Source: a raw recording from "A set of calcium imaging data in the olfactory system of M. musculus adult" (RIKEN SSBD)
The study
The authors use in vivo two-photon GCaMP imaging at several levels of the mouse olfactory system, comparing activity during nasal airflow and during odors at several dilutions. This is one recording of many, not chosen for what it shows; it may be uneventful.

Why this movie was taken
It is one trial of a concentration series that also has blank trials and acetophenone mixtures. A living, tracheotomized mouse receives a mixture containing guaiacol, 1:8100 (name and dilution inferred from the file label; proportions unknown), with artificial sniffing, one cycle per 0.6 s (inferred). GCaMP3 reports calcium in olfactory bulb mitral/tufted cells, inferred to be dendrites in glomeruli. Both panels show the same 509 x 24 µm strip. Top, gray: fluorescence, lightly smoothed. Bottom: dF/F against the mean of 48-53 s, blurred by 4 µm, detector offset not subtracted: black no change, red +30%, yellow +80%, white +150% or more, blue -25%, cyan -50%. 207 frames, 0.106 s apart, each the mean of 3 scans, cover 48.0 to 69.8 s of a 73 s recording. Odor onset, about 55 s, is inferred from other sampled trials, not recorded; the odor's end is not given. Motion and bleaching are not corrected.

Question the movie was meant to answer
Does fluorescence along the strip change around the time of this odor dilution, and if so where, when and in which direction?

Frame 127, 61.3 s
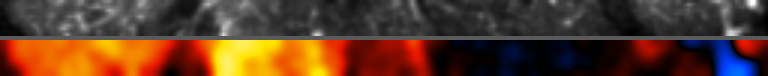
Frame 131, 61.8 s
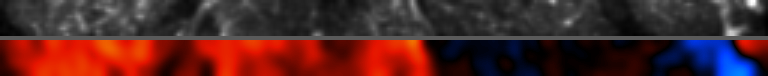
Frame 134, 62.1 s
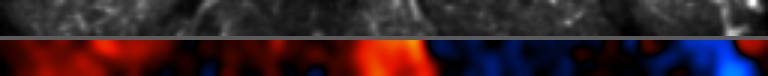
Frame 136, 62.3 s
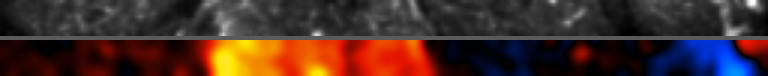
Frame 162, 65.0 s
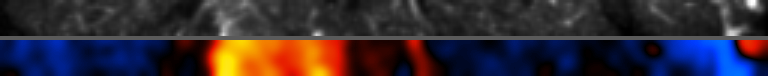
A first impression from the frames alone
Strong odor response stops for one sniff after the probable odor end, then returns and follows the sniff to the end of the recording. Calcium signal answers the 61.1 s sniff at about 95%, decays through the next expected sniff to about 5% at 62.1 s, then climbs to 56% by 62.3 s. It peaks at 81-86% on later sniffs and is still near 67-70% at 69.6 s. Simple odor washout should decline monotonically, so the near-complete gap needs a separate explanation. Candidates are receptors or axon terminals recovering from adaptation or depolarization block while residual odor stays above threshold, a brief wave of inhibition at offset, or a transient odor-free interval as the line switches. Earlier notes report the same pause in one other guaiacol and two acetophenone trials but not in a blank, which favors a repeatable event. The recovered signal is strongly sniff-modulated, so it is not merely slow GCaMP3 decay.

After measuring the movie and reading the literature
Smell response pauses after odor, then returns
After the odor was probably switched off, one patch of a mouse's smell centre went silent and about two sniffs later began answering every sniff again until the end of the excerpt, in all four odor trials examined and not in the one no-odor trial; in two of the four a strong response skipped exactly one sniff.

The cause of this event cannot be tested here: no odor, airflow or sensory-axon trace exists. What can be seen is as follows.

In the main trial the strongly driven territory B answers the sniff at 61.1 s (95% on the color scale), decays to 6% by 62.1 s, and climbs again at the next sniff. Sniff-by-sniff rises are 41-89 up to offset, -24 on one sniff, then 65-144 on every later one measured. The breathing rhythm continues, the tissue does not move in sampled frames, and the fall is no faster than ordinary washout. Frame averaging and blur are too fine to produce it.

The return after offset occurs in four of four odor trials and in none of one blank. The exact one-sniff gap is rarer: two of four. In guaiacol 1:900 B had sunk to its airflow level and lost at least two sniffs; in acetophenone 1:300 it had been silent since about 60.5 s, so only the return is clear.

Two regularities stand out. First, in four of four trials B restarts on the second sniff after the low-sensitivity territory D is first reduced. Second, the growth that follows is graded: 0.7, 0.9, 2.5 and 3.7 s to 90% of maximum, in the same order as the loss of response during odor. The graded part fits a sensitive, adapting input recovering as odor washes out, and the sniff-locked tail fits residual odor. Both are inferences. I give this explanation about 50%.

A short drop in delivered odor at the valve switch is a serious rival (32%): restart is time-locked, and the blank shows that switching alone excites territory A by 97% and 74%. Neighbouring C rises on the gap sniff in three of three trials where it was not silenced, which argues against a stimulus-free nose, but only acetophenone 1:900 shows a separate transient; in the main trial C is a slow ramp. Inhibition at offset has no independent support, and the blank is inconclusive. Depolarization block, one of the first reader's candidates, cannot alone explain the main trial, where B was still at 220%; there the late response also does not exceed the last odor sniff.

The nearest paper opened, PMC13066794, reports persistent post-odor activity and rebound in mouse glomeruli. What remains is a pause followed by sniff-locked return in a territory excited by the odor. Relevant papers on peripheral adaptation were not accessible, and the source paper was not found. The evidence is one mouse, one area, one trial per condition. A nostril odor trace would decide between the two leading explanations.

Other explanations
1. Delivery transient, about 32%: cleaner air at the switch, then re-entry of adsorbed odor.
For: in 4 of 4 odor trials low-sensitivity D is reduced on one sniff (rises -2, 32, 14, 30 against 29, 67-70, 54, 69), B has no odor-sized response on the next, and B restarts on the one after. In the main trial D's response is weak. The blank shows that the switch itself is a stimulus: territory A jumps 97% at about 55.3 s and 74% at 61.3 s, and B and C are raised between these times.
Against: C rises on the gap sniff in 3 of 3 trials where C was not silenced (37, 40, 49). This control is weaker than that count: only Acp 1:900 shows a separate transient (peak 62.1 s). In Gua 1:900 C peaks at 62.2 s and then stays up, and in the main trial C climbs as a slow ramp from 61.4 to 62.2 s after a small rise of 10 on the preceding sniff. C may also be sensitive to a trace that B misses. Not excluded.

2. Brief inhibition of B at offset, about 12%.
For: loss of even the airflow response, sharp B/C border.
Against: no independent sign; the blank is inconclusive (rises 7 and 6 against 26±17); PMC8059884 reports that M/T suppression nearly always came with reduced glutamate input.

3. Central afterimage without residual odor, about 4%. Sniff-locking argues against it for B; C's poorly modulated plateau after offset could be one.

4. Motion, focus, frame or pump artefact, about 2%.

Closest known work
Nearest opened: PMC13066794 (passages). Mouse bulb glomerular imaging with PID-checked odor timing, acetophenone among the odors. Same: activity changes at odor offset, long post-odor activity, rebound after suppression during odor. Differs: population ON/OFF anticorrelation; no pause followed by sniff-locked return in a glomerulus that was excited by the odor, in the passages read. What is left as new: this pause-and-return pattern, in one area.

PMC3578271 (opened, passages): juxtaglomerular OFF cells; same, offset response; differs, interneurons, no pause-and-return.
PMC6397952 (opened, passages): M/T spikes code concentration steps between sniffs; same, response to decrements; differs, no silence-and-return found.
PMC8059884 (opened, passages): adapting, suppressive and outlasting glutamate input; same, input dynamics shape output; differs, no such offset gap found.
PMC11908152 (opened, passages): M/T glomeruli whose response falls at high concentration; differs, they state that it is not rapid adaptation, and no offset rebound was found.
PMC8474650, PMC4585128 (opened, passages): M/T adaptation and peripheral habituation, recovery over seconds to minutes.
PMC3610170, PMC8127944, PMC5890244 (opened, passages): sniffing, plume and M/T dynamics; no gap found.
PMC3761593, PMC6666444, PMC2269541: tried, not in the open collection; leads only. The last two (peripheral adaptation) could hold the closest match.

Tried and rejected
My own first claim, exactly one lost sniff at every dilution: rejected on recheck; it holds in 2 of 4 odor trials.
'C answers normally on the missing sniff': narrowed; 3 of 3 unsilenced trials show a rise, but one is a slow ramp and one merges into a plateau.
Pump pause: sniff period and phase are kept.
Motion or focus: sampled shifts at most 0.5 px.
Display saturation or color scale: gray and color panels agree.
Frame averaging: each frame is 3 scans over 0.106 s, and the gap and return span many frames, so averaging cannot create them. It limits timing to about 0.1 s. Blur (4 um) cannot create a gap across B's ~85 um width. Excerpting ends the movie at 69.8 s, so the tail's true duration is unknown. Rises use max minus min in short windows, so are biased upward in noise; this works against finding a gap.
Slow GCaMP3 decay as the late signal: full rises of 65-144 after the gap.
Depolarization block alone for the main trial: B still 220% at the last sniff.
Not runnable: nostril odor trace, airflow trace, axon or glutamate imaging, inhibition block, repeat trials.

